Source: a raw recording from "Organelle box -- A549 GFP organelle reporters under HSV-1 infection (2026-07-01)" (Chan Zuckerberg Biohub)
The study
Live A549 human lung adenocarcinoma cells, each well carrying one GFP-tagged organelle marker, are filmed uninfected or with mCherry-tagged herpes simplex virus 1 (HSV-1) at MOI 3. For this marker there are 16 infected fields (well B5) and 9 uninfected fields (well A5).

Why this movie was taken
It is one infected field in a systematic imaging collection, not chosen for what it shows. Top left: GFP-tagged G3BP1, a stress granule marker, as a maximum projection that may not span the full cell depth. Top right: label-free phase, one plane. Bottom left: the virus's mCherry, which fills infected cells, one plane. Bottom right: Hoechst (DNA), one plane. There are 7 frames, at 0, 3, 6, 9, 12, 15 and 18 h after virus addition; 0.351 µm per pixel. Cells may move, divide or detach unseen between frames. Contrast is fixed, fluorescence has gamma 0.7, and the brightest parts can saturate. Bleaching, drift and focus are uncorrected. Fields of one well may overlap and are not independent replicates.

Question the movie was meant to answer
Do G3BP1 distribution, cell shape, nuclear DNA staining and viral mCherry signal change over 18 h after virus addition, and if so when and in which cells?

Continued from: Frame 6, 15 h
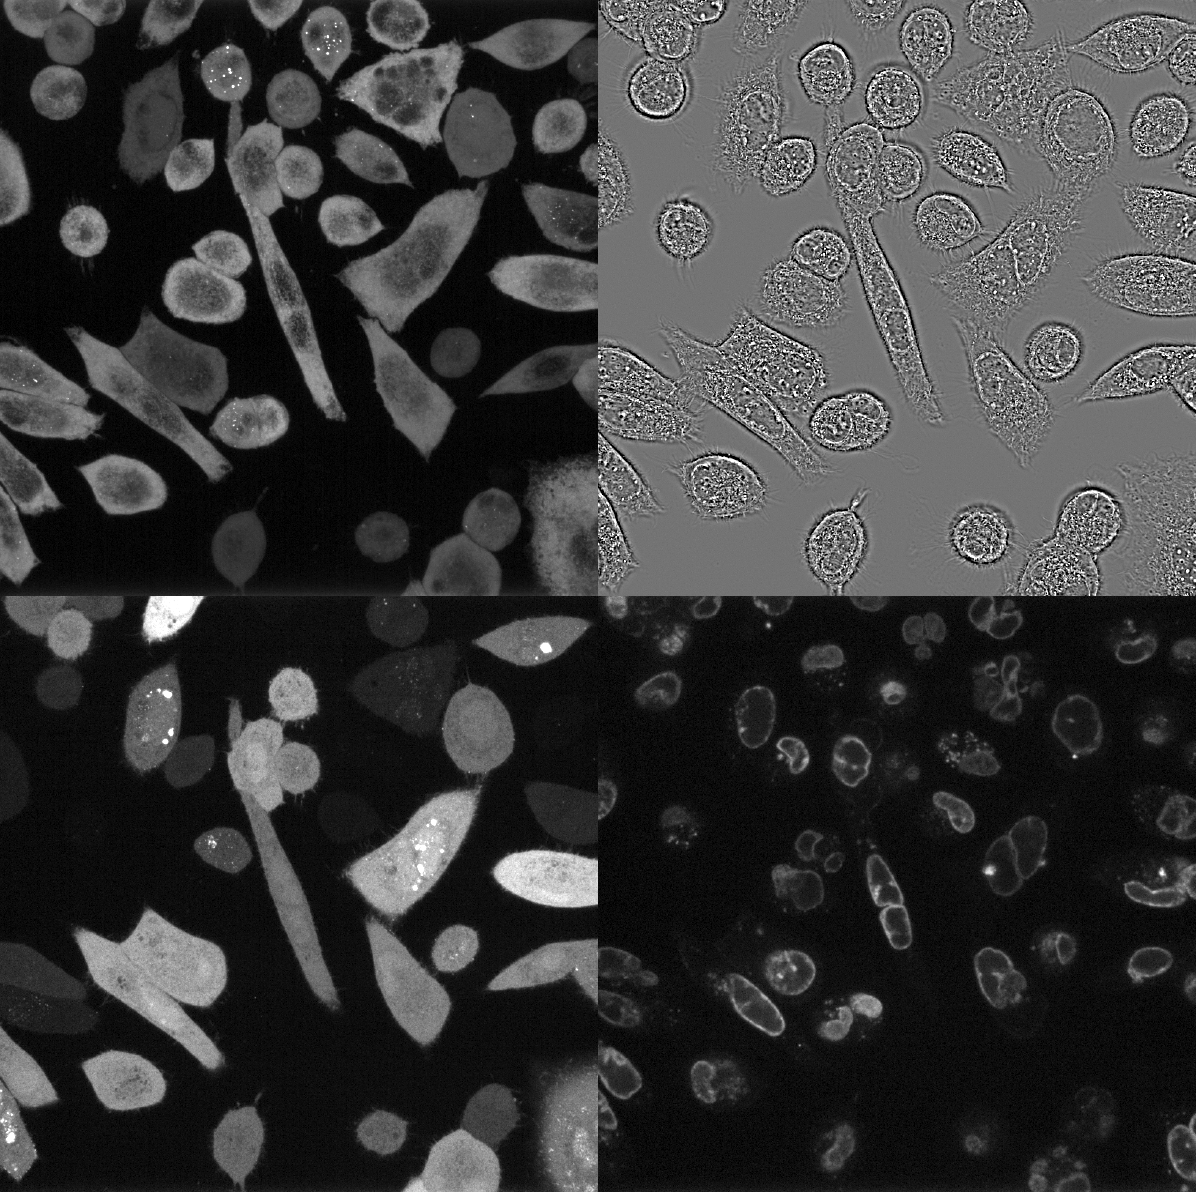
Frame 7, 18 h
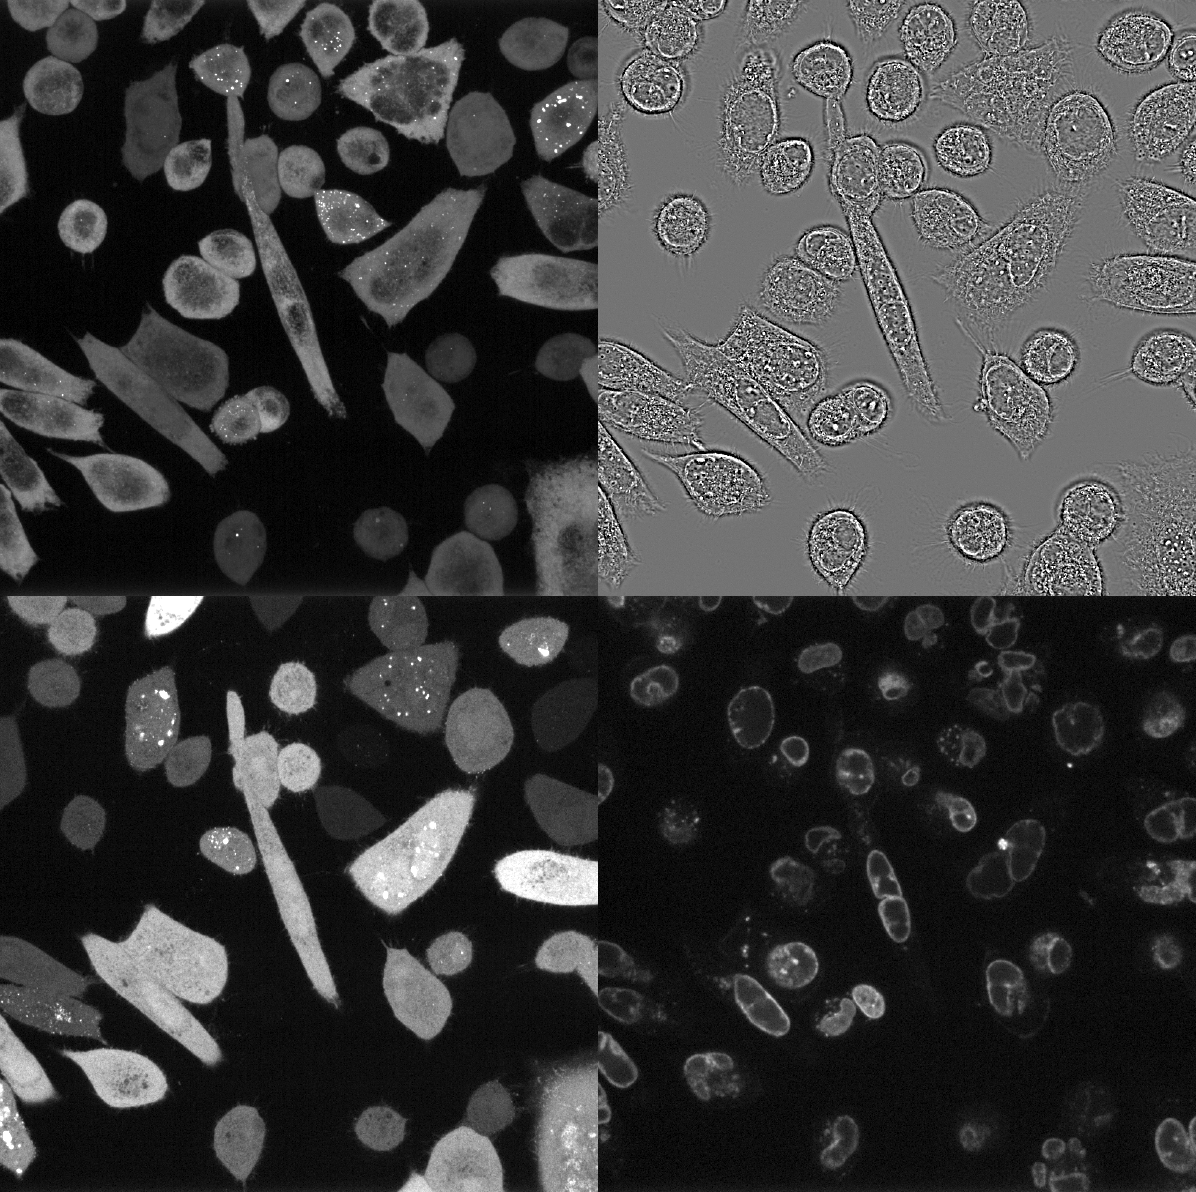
Infected cells can form G3BP1 granules late: the faintly mCherry-positive cell right of centre and another near the upper right, smooth at 15 h, are now full of bright spots. Even the large, strongly positive binucleate cell and the round positive cell near the top gain small spots, and the right-edge cell keeps its spots as mCherry rises further. This weakens the case for viral suppression: control may be incomplete or stage-dependent, with viral RNA perhaps triggering PKR in some cells. These spots could also be other G3BP1 assemblies, since translation is not measured.

Viral expression keeps rising. The multinucleated cell near the top brightens and its mCherry specks become prominent foci, and one left-edge cell does likewise, so viral assemblies or aggregates keep accumulating. Two cells near the top and the lower-centre pair stay spotted and mCherry-negative, so visible viral expression is not required for granules. Uninfected fields show no comparable clusters, so virus exposure or undetected infection probably is involved.

Several spindle-shaped cells have shortened or rounded, strongly and barely positive alike, while others stay long. Mean G3BP1 signal in cells is now about 40% below its starting level, far more than in uninfected fields, so host shutoff is a better explanation than bleaching alone. DNA rims persist.

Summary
HSV-1 expresses its genes and replicates its DNA in the nucleus. Infection can stall host translation and condense G3BP1 into stress granules, although viral proteins such as Us11, ICP34.5 and vhs restrain this response [PMC6821131]. At 0 h these A549 cells kept G3BP1 mostly dispersed in the cytoplasm and lacked detectable mCherry. By 3 h one left-edge cell had G3BP1 spots, and by 6 h several more did, while many cells retracted, G3BP1's nuclear shadow weakened and viral mCherry became just detectable in a few. By 9 h mCherry filled many cells, and it brightened and spread unevenly through 18 h. From 9 h, with a first sign at 6 h, many positive nuclei developed DNA rims around darker interiors, probably because replication compartments displaced host chromatin. Until 15 h G3BP1 spots were concentrated in mCherry-negative or faint cells; some cleared around mCherry onset, others persisted through it. At 18 h new spots filled two faintly positive cells, and smaller ones appeared in some strongly positive cells. G3BP1 signal fell about 40% overall, too much for bleaching alone and possibly through host shutoff.

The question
The movie largely answers what changes and when, less why. Viral mCherry clearly rises, from the first faint cells at 6 h to most cells by 18 h. DNA staining changes from textured to rimmed in many positive cells, clearly from 9 h. G3BP1 forms spots in only a minority of cells, but loses nuclear contrast broadly: nuclear signal goes from about 0.3 of the cytoplasm at 0 h to 0.6 at 6 h and about 0.9 in many cells later. Overlying cytoplasm and true entry cannot be separated in a projection. Cell coverage falls from 73% to 55% by 6 h and 48% by 18 h. Two uninfected fields instead spread to near confluence, keep dividing, retain dark nuclear shadows and show no comparable granule clusters, DNA rims or mCherry. Two other infected fields repeat the retraction, granules and rims. These changes therefore go with infection, within one well per condition, although shape tracks mCherry level poorly. Lobed nuclei also occur without virus. Whether the early rounding and granules in mCherry-negative cells reflect undetected infection or signals from neighbours stays open.

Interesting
1. G3BP1 granules follow no single schedule. They cleared before or around mCherry onset in some cells, persisted through it in a right-edge cell, lasted from 9 to 18 h in mCherry-negative cells near the top, and arose late in two faint ones. Confidence is high in this variety, low on its cause. Faster imaging with phospho-eIF2α and poly(A) RNA staining, and PKR inhibition, would test it.

2. A subset of infected cells builds bright mCherry foci, many within the nucleus along its DNA rim: bright in two cells and faint in two by 9 h, and in more later. They could be viral assemblies or protein aggregates. Their presence is certain, their identity unknown. Z-stacks with capsid and ICP8 staining would separate these.

3. Some cells become multinucleate. The centre-right cell probably fused by 9 h: mCherry surrounded both nuclei while only one was rimmed, and the second followed. The upper one came from a cell in mitosis at 6 h, whose daughters stood apart at 12 h and shared cytoplasm by 15 h, by fusion or failed division. Confidence is moderate to high for the first, low on mechanism for the second. Membrane labelling and frequent imaging would decide.

